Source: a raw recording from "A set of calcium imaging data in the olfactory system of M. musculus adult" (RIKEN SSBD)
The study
In vivo two-photon GCaMP imaging of the adult mouse olfactory system (sensory neurons, their axon terminals in glomeruli, and mitral/tufted cells), comparing activity during nasal airflow and during odors at several dilutions.

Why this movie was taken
It is one of repeated trials on field anterior2 at airflow rates 50, 100 and 200; this is rate 200 (probably mL/min), trial 3. It was not chosen for what it shows and may be uneventful. GCaMP (variant not recorded) in mitral/tufted cell dendrites in glomeruli brightens when calcium rises. Both panels show the same 509 x 509 µm field, 1.99 µm per pixel. Left: fluorescence in gray, fixed contrast. Right: dF/F against the mean of 0-9 s, 4 µm blur: black no change, red +30%, yellow +80%, white +150% or more, blue -25%, cyan -50%. 104 frames, 0.429 s apart, 3-frame running mean, 0.0 to 44.2 s of a 45 s recording. Stimulus times are not recorded; onset near 13 s is only an estimate and the end is unknown. No motion or bleaching correction; sniffs are not resolved, and fast flicker or banding may be aliasing.

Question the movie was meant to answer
Does fluorescence in mitral/tufted cell dendrites change during nasal airflow at this rate, and if so where, when and in which direction?

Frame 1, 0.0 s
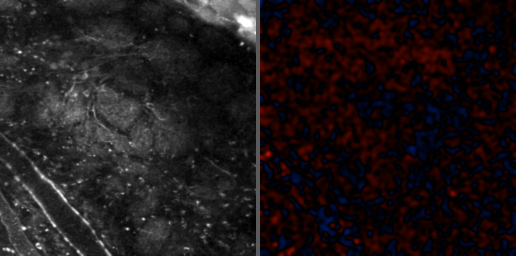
The mitral and tufted cells are near their resting calcium level, before the estimated start of airflow. Their GCaMP-filled apical dendrites branch into tufts that make up the rounded patches of neuropil here, each a glomerulus roughly 50-100 µm across. The clearest ones cluster mid-field, with thin dendrites curving around their borders. Among the converging dendrites lie two compact bodies about 13 µm wide, one triangular with a dark centre where the nucleus excludes GCaMP; both are probably tufted cell somata, which can lie within the glomerular layer (PMC7485133). A large vessel, its lumen dark and its wall bright, runs past; the scattered bright specks are probably autofluorescent or small labelled fragments.

In each glomerulus, axons of sensory neurons sharing one odorant receptor release glutamate onto these tufts, while periglomerular and other local interneurons inhibit both the axon terminals and the dendrites. Other work shows that many olfactory sensory neurons also respond to mechanical pressure, so odorless airflow can drive the bulb (reviewed in PMC13116878). The trial asks whether flow at rate 200 raises dendritic calcium through that input, lowers it through inhibition, or leaves it unchanged, and in which glomeruli.

For now dF/F is weak and mottled. A faint broad excess of about 5% lies over the glomeruli on one side of the central cluster. Repeat trials of this field, at this rate and at lower ones, begin with a similar excess, so it is more likely a start-of-recording transient, such as early bleaching, than spontaneous activity. No glomerulus stands out as active.

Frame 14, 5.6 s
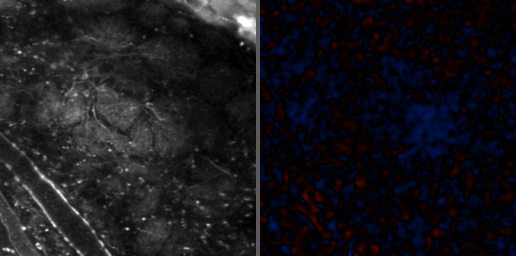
The mitral and tufted cells are fluctuating weakly around rest, still before the estimated airflow onset. The broad excess seen at 0.0 s fades within about a second and is gone by 1.3 s. A comparable excess opens the repeat trials and fades there within 1-3 s, so it probably marks the start of scanning rather than neural activity.

Some later fluctuations follow glomerular boundaries but reach only about 5%. Dendrites in the isolated glomerulus away from the main cluster, then also in its dim neighbour, brighten slightly at 0.9-1.7 s and are back near baseline by 2.6 s. At 5.6 s a faint dip covers the glomeruli flanking the central cluster. Tufts within one glomerulus share sensory input and, in other work, are coupled by gap junctions and glutamate spillover, so spontaneous or breathing-driven activity could lift them together. The dip may be inhibition or simply a lull below the baseline mean; slight focus shifts also remain possible. Any airflow response must exceed this flicker and outlast it.

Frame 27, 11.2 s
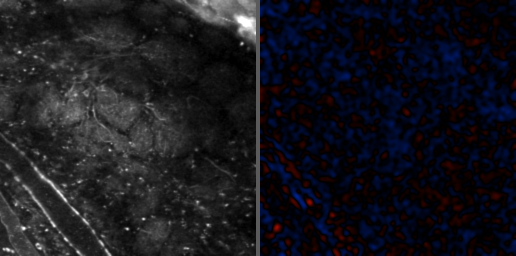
The mitral and tufted cells produce a brief rise in dendritic calcium, then return to rest, still before the estimated airflow onset. At 8.6 s GCaMP brightens weakly across much of the central cluster and its dim flank; by 9.4 s the rise is concentrated in the flank, where the 5.6 s dip lay, and by 10.3 s it is gone. The same dendrites swing both ways within seconds, so the earlier dip was probably part of ongoing fluctuation rather than lasting inhibition.

One glomerulus low in the cluster is slightly up at 7.3 s, then slightly down at 8.6 s while its neighbours rise. A focus shift alone would not readily produce that mismatch, though paired edges along the vessel show some movement. Separate sensory inputs or interneuron inhibition between glomeruli could explain it, as could aliased breathing-linked activity. At 11.2 s no glomerulus is clearly active, and no sustained response has begun.

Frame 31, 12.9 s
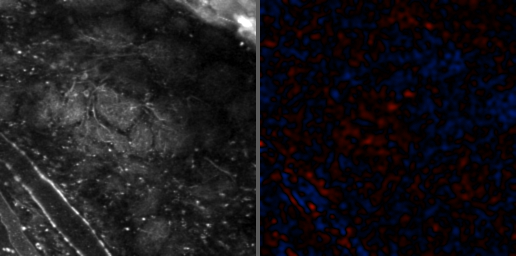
The mitral and tufted cells raise dendritic calcium only marginally in part of the central cluster, close to the estimated onset of airflow. Their tufts sit about 2% below baseline until 12.0 s, then GCaMP lifts to about 2-3% above it across the middle and lower glomeruli by 12.4 s, with patches near 5%, and stays there at 12.9 s. The glomeruli on the flank away from the vessel remain about 2% low, so the rise is not field-wide. If flow has begun, mechanosensitive sensory axons could be releasing glutamate onto these tufts while local interneurons restrain the neighbours, but that is a guess.

The rise is no larger than the earlier spontaneous swings, and the three-frame averaging means two similar frames are weak evidence that it is sustained. A faint glomerulus on the far side of the cluster from the vessel lifts by 1-2% at 11.6-12.0 s, then weakens, showing that background fluctuation continues. Stronger spots near thin dendrites may reflect slight movement.

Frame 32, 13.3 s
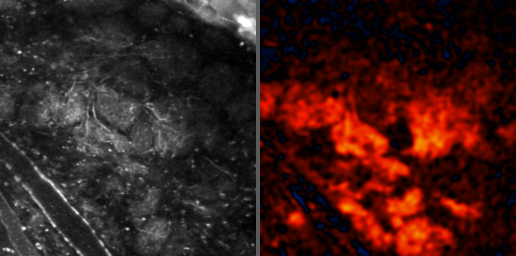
The mitral and tufted cells now respond strongly: calcium rises abruptly in the dendritic tufts of many glomeruli. GCaMP climbs from near baseline to about 35% above it within one frame step, with the brightest tufts higher, far beyond the earlier swings. The lower cluster, the flank away from the vessel, and the isolated glomerulus with its dim neighbour rise together. Sensory axons are probably releasing glutamate, depolarising the tufts and opening calcium channels and NMDA receptors. Repeat trials of this field rise at the same time to within a frame, at this rate and at lower ones, which fits airflow onset and makes a chance strong inhalation unlikely; odor carried in the air line cannot be excluded.

The response is uneven. One round glomerulus between two strong responders stays near baseline, and the large one above it rises only about 10%. Such sharp borders and the unresponsive vessel argue against a focus or illumination change. The tufts still at rest may receive weaker or later input, or be held down by local inhibition. Glomeruli on the far side of the cluster are also still at rest, but the rise grades smoothly along the scan, so their rows may simply have been imaged before the onset.

The flank was low at 12.9 s but is now among the strongest, so that earlier weak pattern did not predict this response. Averaging blurs the exact onset, and its duration is not yet known.

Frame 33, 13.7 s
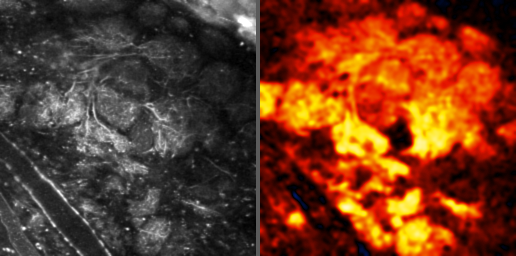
The mitral and tufted cells deepen their response and many more glomeruli join in. In the early responders, GCaMP roughly doubles its rise to about 80% above baseline, and past 100% in the brightest tufts. Glomeruli on the far side of the cluster from the vessel, still near rest at 13.3 s, reach about 40-50%. Their one-step lag follows scan order rather than any anatomical border, and it shrinks in a repeat trial whose onset fell at the end of a scan. It is therefore mainly one shared onset caught mid-scan, and three-frame averaging stretches it into a ramp.

A thin dendrite curving round the large central glomerulus toward a strong responder brightens more than the tufts beside it. Calcium therefore rises in the shaft too, probably through propagating spikes and voltage-gated channels.

The round glomerulus at rest stays within about 3% of baseline although its tufts are labelled and neighbours in the same scan rows are up by about 80%. That shows how little neighbouring light leaks into it, and points to weak flow input, effective local inhibition or a longer latency. The large one above it, weak at 13.3 s, now rises about 30-40%: it responds, but less than its neighbours.

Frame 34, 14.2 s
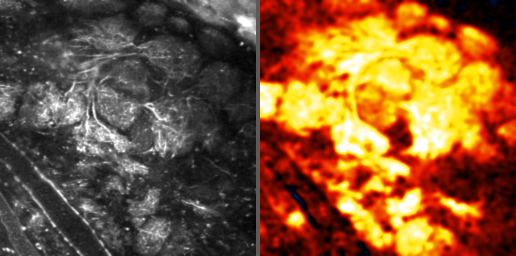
The mitral and tufted cells are still loading calcium, and the glomeruli that appeared to join late are catching up with the early ones. Tufts on the far side of the cluster from the vessel roughly double their rise to about 75-90% above baseline, while the strongest early responders gain less proportionally, averaging about 105-125% with their brightest tufts at 150% or more. Sensory drive is probably continuing, with GCaMP's slow kinetics and the frame averaging adding to the climb. The lag of the far side still follows scan order, so it need not mean a slower circuit.

The large central glomerulus reaches only about 60%, with its lower part weakest. The round glomerulus that had stayed at rest now begins to rise, to about 14%. Its neighbours' light added no more than about 3% a frame ago, when they were already up by 80%, and the lift is even from edge to centre, so these tufts have probably started to respond themselves, late. Narrow gaps between tufts rise less, consistent with calcium signal concentrated in glomerular dendrites rather than the surrounding periglomerular tissue.

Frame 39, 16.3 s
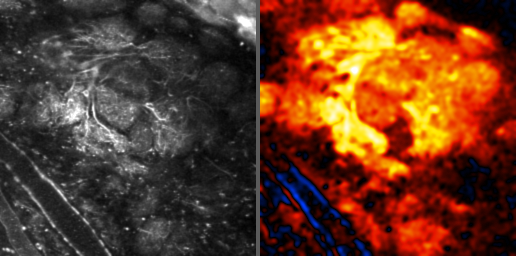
The mitral and tufted cells reach their calcium peak at about 14.2-14.6 s, then decline at rates that differ between glomeruli. Small glomeruli near the vessel fall first, from about 100% or more above baseline to roughly 15-40% by 16.3 s. Glomeruli on the far side of the cluster fall to about 50-60%, while the lower cluster and the thin dendrites feeding it stay near 80-100%. Sensory adaptation, presynaptic inhibition by periglomerular cells or the end of a brief airflow could cause the decline. Persistent input or recurrent dendritic excitation may sustain the slow group.

The round glomerulus that was at rest gives its own brief response: it climbs to about 40% at 15.0-15.4 s, as its neighbours fade, and is back to about 16% by 16.3 s. The whole tuft rises evenly, and the same delayed transient recurs in repeat trials, so neither scattered light nor tissue movement explains it. Weaker sensory drive that takes longer to reach threshold, or early inhibition that then lifts, could delay it.

The vessel darkens progressively as both walls begin to move outward, from about 47 to 49 µm apart by 16.3 s. Opposite movement of the two walls means dilation rather than displacement, probably activity-driven hyperaemia.

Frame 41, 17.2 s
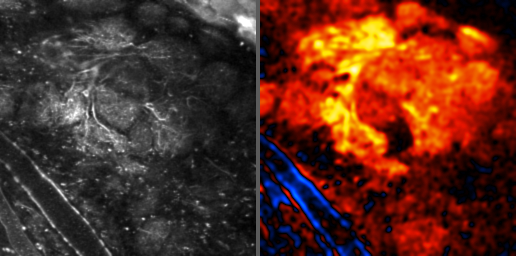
The mitral and tufted cells keep clearing calcium, and the lower cluster, slow to fall until now, joins the decline. Its tufts drop from about 80-110% above baseline to roughly 50-80%, while the fan of dendrites above the central glomerulus loses less. Within the lower cluster, the thick processes along its margins stay high as the finer tuft between them fades. Thick dendrites have less membrane per volume and so probably extrude calcium more slowly, although continued spiking could also sustain them. The large central glomerulus settles near 25-35% and the spared one returns almost to baseline. Falling sensory drive fits this, but most responders remain elevated.

The vessel darkens further, while thin bright strips appear just outside both walls. A sideways shift would brighten only one outer edge, so this pattern favours dilation, probably activity-driven hyperaemia a few seconds after the neurons fired. Residual neuropil signal or focus change could still contribute.

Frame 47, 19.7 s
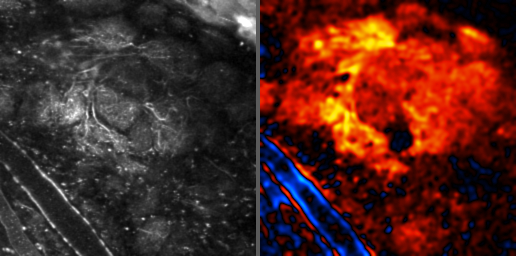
The mitral and tufted cells settle onto a sustained plateau, roughly 30-60% above baseline in most main-cluster glomeruli, with a small shared ripple on it. In the lower cluster GCaMP climbs from about 44% at 17.6-18.0 s to 57% at 18.9-19.3 s and slips to 48% at 19.7 s. The flank away from the vessel rises from 42 to 54% and falls to 35%, and the bright glomerulus on the vessel side of the large central one follows the same course. Several glomeruli therefore rise together; no single one reactivates. The ripple reaches glomeruli later the further along the scan they lie and cuts across their borders, so it is probably a faster rhythm, such as breathing-locked sensory input, sampled too slowly. Passive clearance alone would give neither the plateau nor the ripple, so the sensory axons are probably still driving the tufts.

The round glomerulus that responded late is back within about 2% of baseline, so it takes part in the brief transient but not in the plateau. Its receptor or its local inhibition may pass only the onset of flow.

The fan of dendrites remains highest, at roughly 60-80%. The vessel reaches its widest, about 52 µm at 18.9-19.7 s against 46 µm at rest, with both walls displaced outward.

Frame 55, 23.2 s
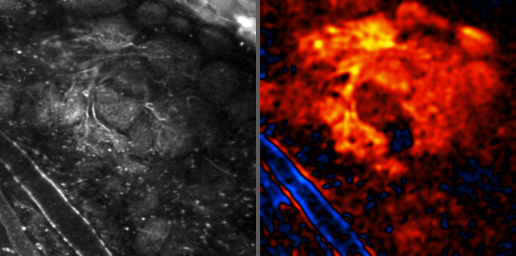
The mitral and tufted cells ride a second swell of calcium and then relax, so the network is still being driven about 8-10 s after the response began. Calcium in the lower cluster sits near 45% above baseline at 20.2 s, climbs to about 55% at 21.9 s, and falls to about 40% by 23.2 s. The flank goes from 30 to 43 to 25%. The fan of dendrites has its own crest earlier, near 68% at 20.6 s, and holds about 55% afterward. Between fan and lower cluster the crest arrives progressively later along the scan, and the two swells are about 3 s apart. Repeat trials show similar sweeps with different timing. A rhythm near 2 Hz imaged at 2.3 frames per second would produce this pattern, and breathing in anesthetized rodents runs at 2-4 Hz (PMC7378796). The swell is therefore probably aliased breathing-locked input to all these glomeruli, not a separate burst.

The round late responder stays within about 2% of baseline through the swell and slips to about 4% below as its neighbours fade. A purely lateral inhibition from those neighbours would predict the deepest dip at their peak, though a little of their scattered light could mask one. The vessel narrows slowly, from 52 to about 50 µm, and does not follow the swell.

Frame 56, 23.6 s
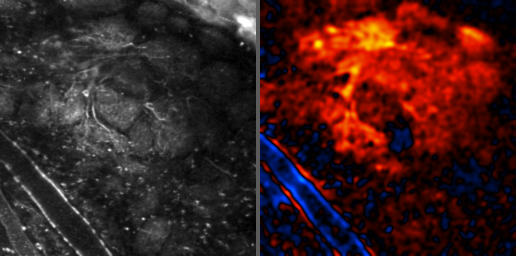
The mitral and tufted cells lose calcium in nearly every responding glomerulus, carrying on the fall from the last swell. Tufts in the lower cluster drop from about 40% to 27% above baseline on average, the flank from 25 to 17%, and those on the far side of the cluster from about 26% to 21%. The fall now exceeds the resting flicker of about 2% and has taken the lower cluster below the trough between the swells, so shared drive is probably weakening, although one frame cannot show that airflow has ended. The thick dendrites entering the lower cluster and the fan above it stand out more as the finer tufts fade around them. This again fits slower calcium clearance from thick processes, though continued firing could also hold them up.

The round late responder slips further, to about 7% below baseline, and its deficit spreads slightly toward the adjoining edge of the large central one. Falling scattered light from its neighbours could unmask such a dip without any new inhibition. The vessel remains dilated, near 50 µm.

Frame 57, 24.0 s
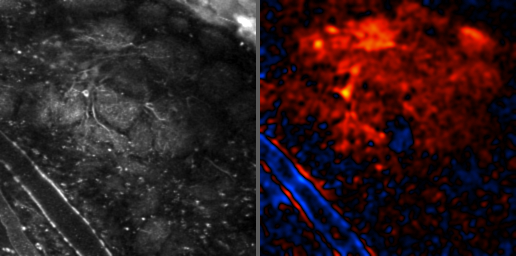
The mitral and tufted cells lose calcium faster now, and almost all the responding glomeruli fall together. GCaMP in the lower cluster drops from about 27% to 15% above baseline on average, tufts on the far side of the cluster from about 21% to 12%, and the fan from about 50% to 30%. So broad a fall suggests that shared sensory drive has weakened, through a trough in breathing-linked input or the end of airflow. Static bright specks keep their brightness, so a focus shift is an unlikely cause.

One cell does the opposite. The triangular body where thick dendrites converge between the fan and the lower cluster rises from about 68% to 77%, continuing a climb from about 47% near 20.6 s, and a fine process leading from it brightens too. It is a cell body about 13 µm across whose dark nucleus showed at rest, probably a tufted cell. Its position is steady, so it is probably firing more as the tufts around it fall silent, perhaps because inhibition of this cell is lifting.

The round late responder sits about 8% below baseline, its deficit a little wider but scarcely deeper.

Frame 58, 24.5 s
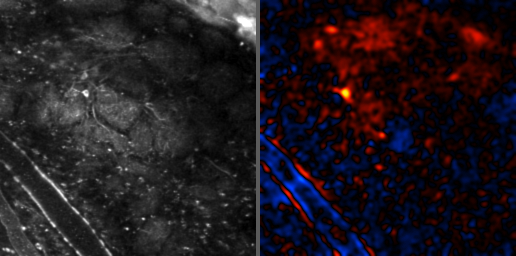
The mitral and tufted cells lose most of their remaining elevated calcium in a single step, so the shared excitation has probably dropped sharply. GCaMP falls to about 4% above baseline in the lower cluster, to near baseline across much of the cluster's far side, and from about 30% to 15% in the fan. Glomeruli that had decayed at different rates now fall together, and repeat trials at this rate drop at the same time to within about a frame. A breathing trough would not recur so exactly, so this is almost certainly the end of the airflow, some 10-11 s after onset. Frame averaging would spread an abrupt stop over several frames, as seen since 23.6 s.

The triangular cell body brightens again, to about 85% above baseline, while the dendrites around it go quiet. It holds its position and does the same in the other trials at this rate, so tissue movement does not explain it; this cell is excited as flow ends. Release from inhibition is the likeliest cause.

The round late responder reaches its lowest level, about 11% below baseline, and slight deficits appear in the tissue around it. Its neighbours are now close to rest, so loss of their scattered light cannot push it below its own baseline; reduced tonic input or lingering inhibition are better candidates. The vessel is narrowing slowly but still dilated, near 49 µm.

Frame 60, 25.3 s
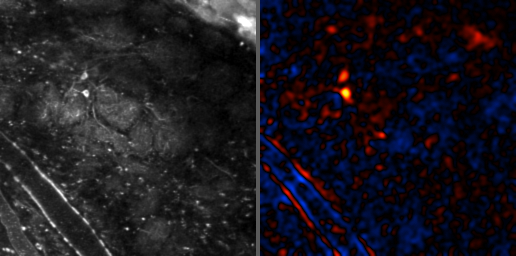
The mitral and tufted cells have now cleared nearly all their airflow-evoked calcium in the tufts, while two cell bodies among the dendrites are active. In the fan, slowest until now, GCaMP falls from about 15% above baseline to about 2%, most of it by 24.9 s, and much of the far side of the cluster slips about 3% below baseline. With no rebound, the end of airflow near 23.6-24.5 s is well supported.

The triangular cell body peaks at about 85% at 24.9 s and still holds about 80%. Beside it the second compact body, about 13 µm across and faintly visible at rest, climbs from about 15% at 24.0 s to 50% at 25.3 s. Both stay in place, static specks near the cluster do not change, and both cells brighten at this time in the other trials at this rate. They are therefore excited after the flow stops. Such OFF responses are known in a small minority of cells around glomeruli (PMC3578271); rebound from inhibition is a likely mechanism here, though not shown.

The round late responder remains about 9% low and the isolated glomerulus about 7% low. These undershoots recur in repeat trials, so they probably reflect reduced input or lingering inhibition more than drift. The vessel continues to narrow, to just under 49 µm.

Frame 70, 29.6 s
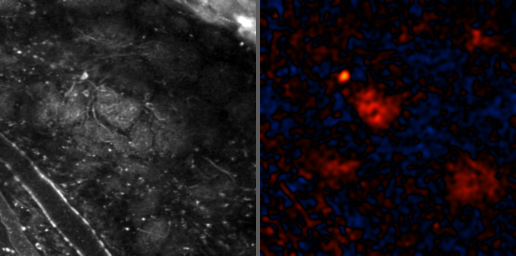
A few groups of mitral and tufted cells raise dendritic calcium after the airflow-evoked signal has cleared. Tufts in the large central glomerulus, only a moderate responder to the flow, start rising by 26.2-26.6 s and hold about 10-15% above baseline from 27.5 s to now, with patches near 25%. A dim, distant glomerulus beside a thin isolated dendrite climbs more slowly to about 10-15%, and one between the cluster and the vessel joins clearly only at 29.6 s, at about 10%. Most former strong responders stay near baseline, so this is not the shared swell of 20-23 s. Confinement to whole glomeruli favours neural activity over focus change. The same three glomeruli rise at similar times in the other trials at this rate, so this is a delayed response tied to the flow rather than spontaneous firing. Slow release from lateral inhibition could produce it, as could lingering sensory input.

The two cell bodies fire in sequence. The triangular one fades to about 10% by 28-29 s while the compact one climbs to about 75% at 28.3 s and falls to about 50% by now, each at its own fixed place. Nearby cells can therefore carry distinct offset timing.

The vessel narrows back to its resting width of about 46 µm by 28.3 s, so its dilation outlasts the flow by about 4 s.

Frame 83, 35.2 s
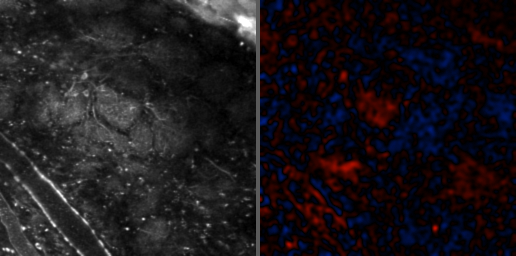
The late-active mitral and tufted cells relax, but each glomerulus keeps its own time course, so their drive is local rather than shared. The dim, distant glomerulus peaks near 30.5 s at about 13% above baseline and subsides to roughly 5%. Tufts in the large central glomerulus hold near 12-15% until 32.6 s, drop to about 4% by 34.3 s and recover slightly, within the earlier flicker. The glomerulus between the cluster and the vessel peaks near 15% at 31.7-32.2 s and stays at about 11-12%.

Activity this long after the end of airflow outlasts a simple rebound from inhibition. It is nevertheless tied to the stimulus, because these glomeruli show the same late humps in repeat trials; the one nearest the vessel does so even at the lowest rate. Slow recurrent excitation among sister dendrites, slowly lifting inhibition, or residual odor reaching particular receptors are alternatives.

Most former strong responders do not rejoin; the flank away from the vessel sits slightly low at 35.2 s. Inhibition or reduced input is possible, as are bleaching and drift. The compact cell body fades to about 5% by 33.0 s and returns to about 15% near 34.8-35.2 s, a small bout that could be renewed firing. The vessel stays near its resting width, so the faint streaks along its wall reflect only slight tissue movement.

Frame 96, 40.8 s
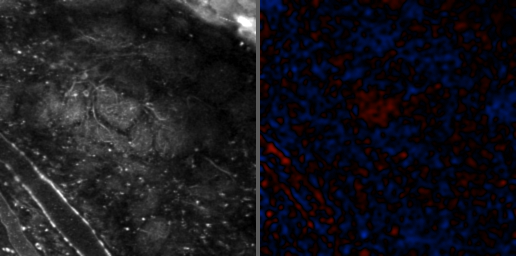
The late-active mitral and tufted cells return toward rest one glomerulus at a time. In the glomerulus between the cluster and the vessel, the last to join, calcium holds near 11-12% above baseline until 36.0 s, then fades into the background by about 39 s. The dim, distant glomerulus declines from about 5% and is near baseline at 40.8 s. Tufts in the large central one stay at roughly 4-5%, close to the resting flicker, some 14 s after they first rose. GCaMP normally clears within a few seconds, so the slow tail probably requires continued calcium entry, through weak sensory input or recurrent excitation among sister dendrites. Slow local drift is possible at this amplitude.

The flank away from the vessel stays slightly low through 37.8 s but is close to baseline at 39.1 s. That recovery weakens the earlier bleaching explanation and favours fluctuating input, inhibition or focus. Changing paired streaks along the vessel again indicate small tissue movements, without any change in its width.

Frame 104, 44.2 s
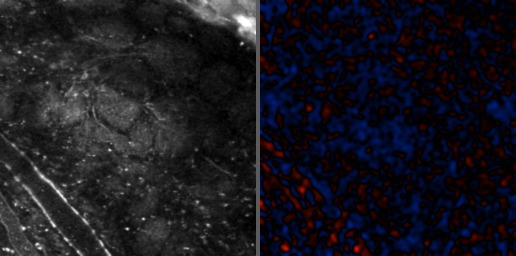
The mitral and tufted cells end the recording near rest, with the last glomerulus active after the flow now quiet. Tufts in the large central glomerulus lose their remaining 4-5% elevation by 41.2 s and do not regain it. That fits the end of weak sensory or recurrent drive, although the signal was already close to the flicker.

The dim, distant glomerulus, quiet at 40.8 s, lifts to about 3-4% from 41.6 to 43.8 s and fades by 44.2 s. This is only slightly above its resting fluctuation and may be spontaneous or breathing-linked. It does not change the reading of its earlier, larger rise as a delayed response to the flow. Slight, shifting deficits elsewhere in the cluster are no larger than earlier fluctuations.

In this trial, then, calcium rose in most visible glomeruli from about 13.3 s, peaked near 14.6 s, held a plateau and largely cleared by 25 s. One round glomerulus responded about half a second late and only briefly, and two cell bodies and a few glomeruli became active after the flow stopped. Stimulus times are not recorded, but the same onset and end in repeat trials tie the response closely to the airflow.

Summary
Sensory axons carrying one receptor type release glutamate onto mitral and tufted cell tufts in each glomerulus, while local interneurons restrain both. GCaMP reports the resulting dendritic calcium. Until 12.9 s the tufts fluctuated by a few percent around rest. From 13.3 s calcium rose abruptly in most visible glomeruli, peaking near 14.6 s at over 100% above baseline in the strongest. One round glomerulus responded later and briefly, reaching about 40% at 15.0-15.4 s and returning to rest by 17.6 s.

Recovery differed between glomeruli. Small ones near the vessel had largely faded by 16-20 s, whereas the main cluster held a plateau and the fan of dendrites stayed highest. Ripples about 3 s apart crossed the plateau along the scan, probably aliased breathing-locked input. Calcium then fell almost everywhere between 23.6 and 25.3 s, when flow almost certainly ended. Two cell bodies, probably tufted cells, brightened as the tufts fell silent, and from about 26 s three glomeruli, including the large central one, became weakly active. By 44.2 s the tufts were near rest. The vessel dilated from about 46 to 52 µm by 19 s and recovered by 28 s.

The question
Yes: dendritic fluorescence rose in most visible glomeruli, from about 13.3 s until nearly 25 s. The 13.3-14.6 s frames show the rise, 13.7 s shows its pattern, and 19.7 s and 25.3 s show its uneven decay. The lower cluster and both its flanks responded strongly, the large central glomerulus moderately, and the round one late and briefly. After the flow, a few glomeruli rose by only 10-15%. No glomerulus showed a large decrease; the round one dipped about 10% after the flow. Similar undershoots in repeat trials, with the neighbours at rest, suggest inhibition or reduced input rather than lost scattered light.

The movie answers where, when and in which direction clearly. Stimulus times are missing, but all four trials at this rate rise and fall at nearly the same times, so a chance inhalation is unlikely; odor in the air line remains possible. In the single trials examined at lower rates, the initial peak was similar but the plateau was smaller at rate 100 and almost absent at rate 50. The sustained part therefore seems to depend on flow rate, though more trials are needed.

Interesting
1. The round glomerulus was at rest at 13.7 s between strong responders, then rose. The delay recurs in repeat trials and is clear; its cause is unknown. Its receptor may be weakly flow-sensitive, or early inhibition may hold it down. Axon-terminal imaging and local GABA-receptor block would separate these.

2. Two cell bodies rose as flow ended, one peaking near 25 s and the next near 28 s, and three glomeruli followed. All recur in the four trials at this rate, so they are tied to the stimulus. Known OFF responses in a minority of cells around glomeruli (PMC3578271) make rebound from inhibition likely for the cell bodies, but the slower glomeruli may need recurrent excitation or residual odor. Varying flow duration would test it.

3. Glomeruli near the vessel decayed within seconds, while the fan and its thick dendrites stayed high until about 24 s. Input adaptation, cell type (mitral versus tufted) or slow clearance from thick processes could explain this. I am confident of the difference. Paired axon and dendrite imaging, with faster scanning and respiration recording, would test it.

4. The vessel widened as both walls moved outward, lagging the calcium peak by 4-5 s, and widened less in the lower-rate trials. Activity-driven dilation is well supported; the vessel type is not shown. Plasma dye and line scans would identify it.

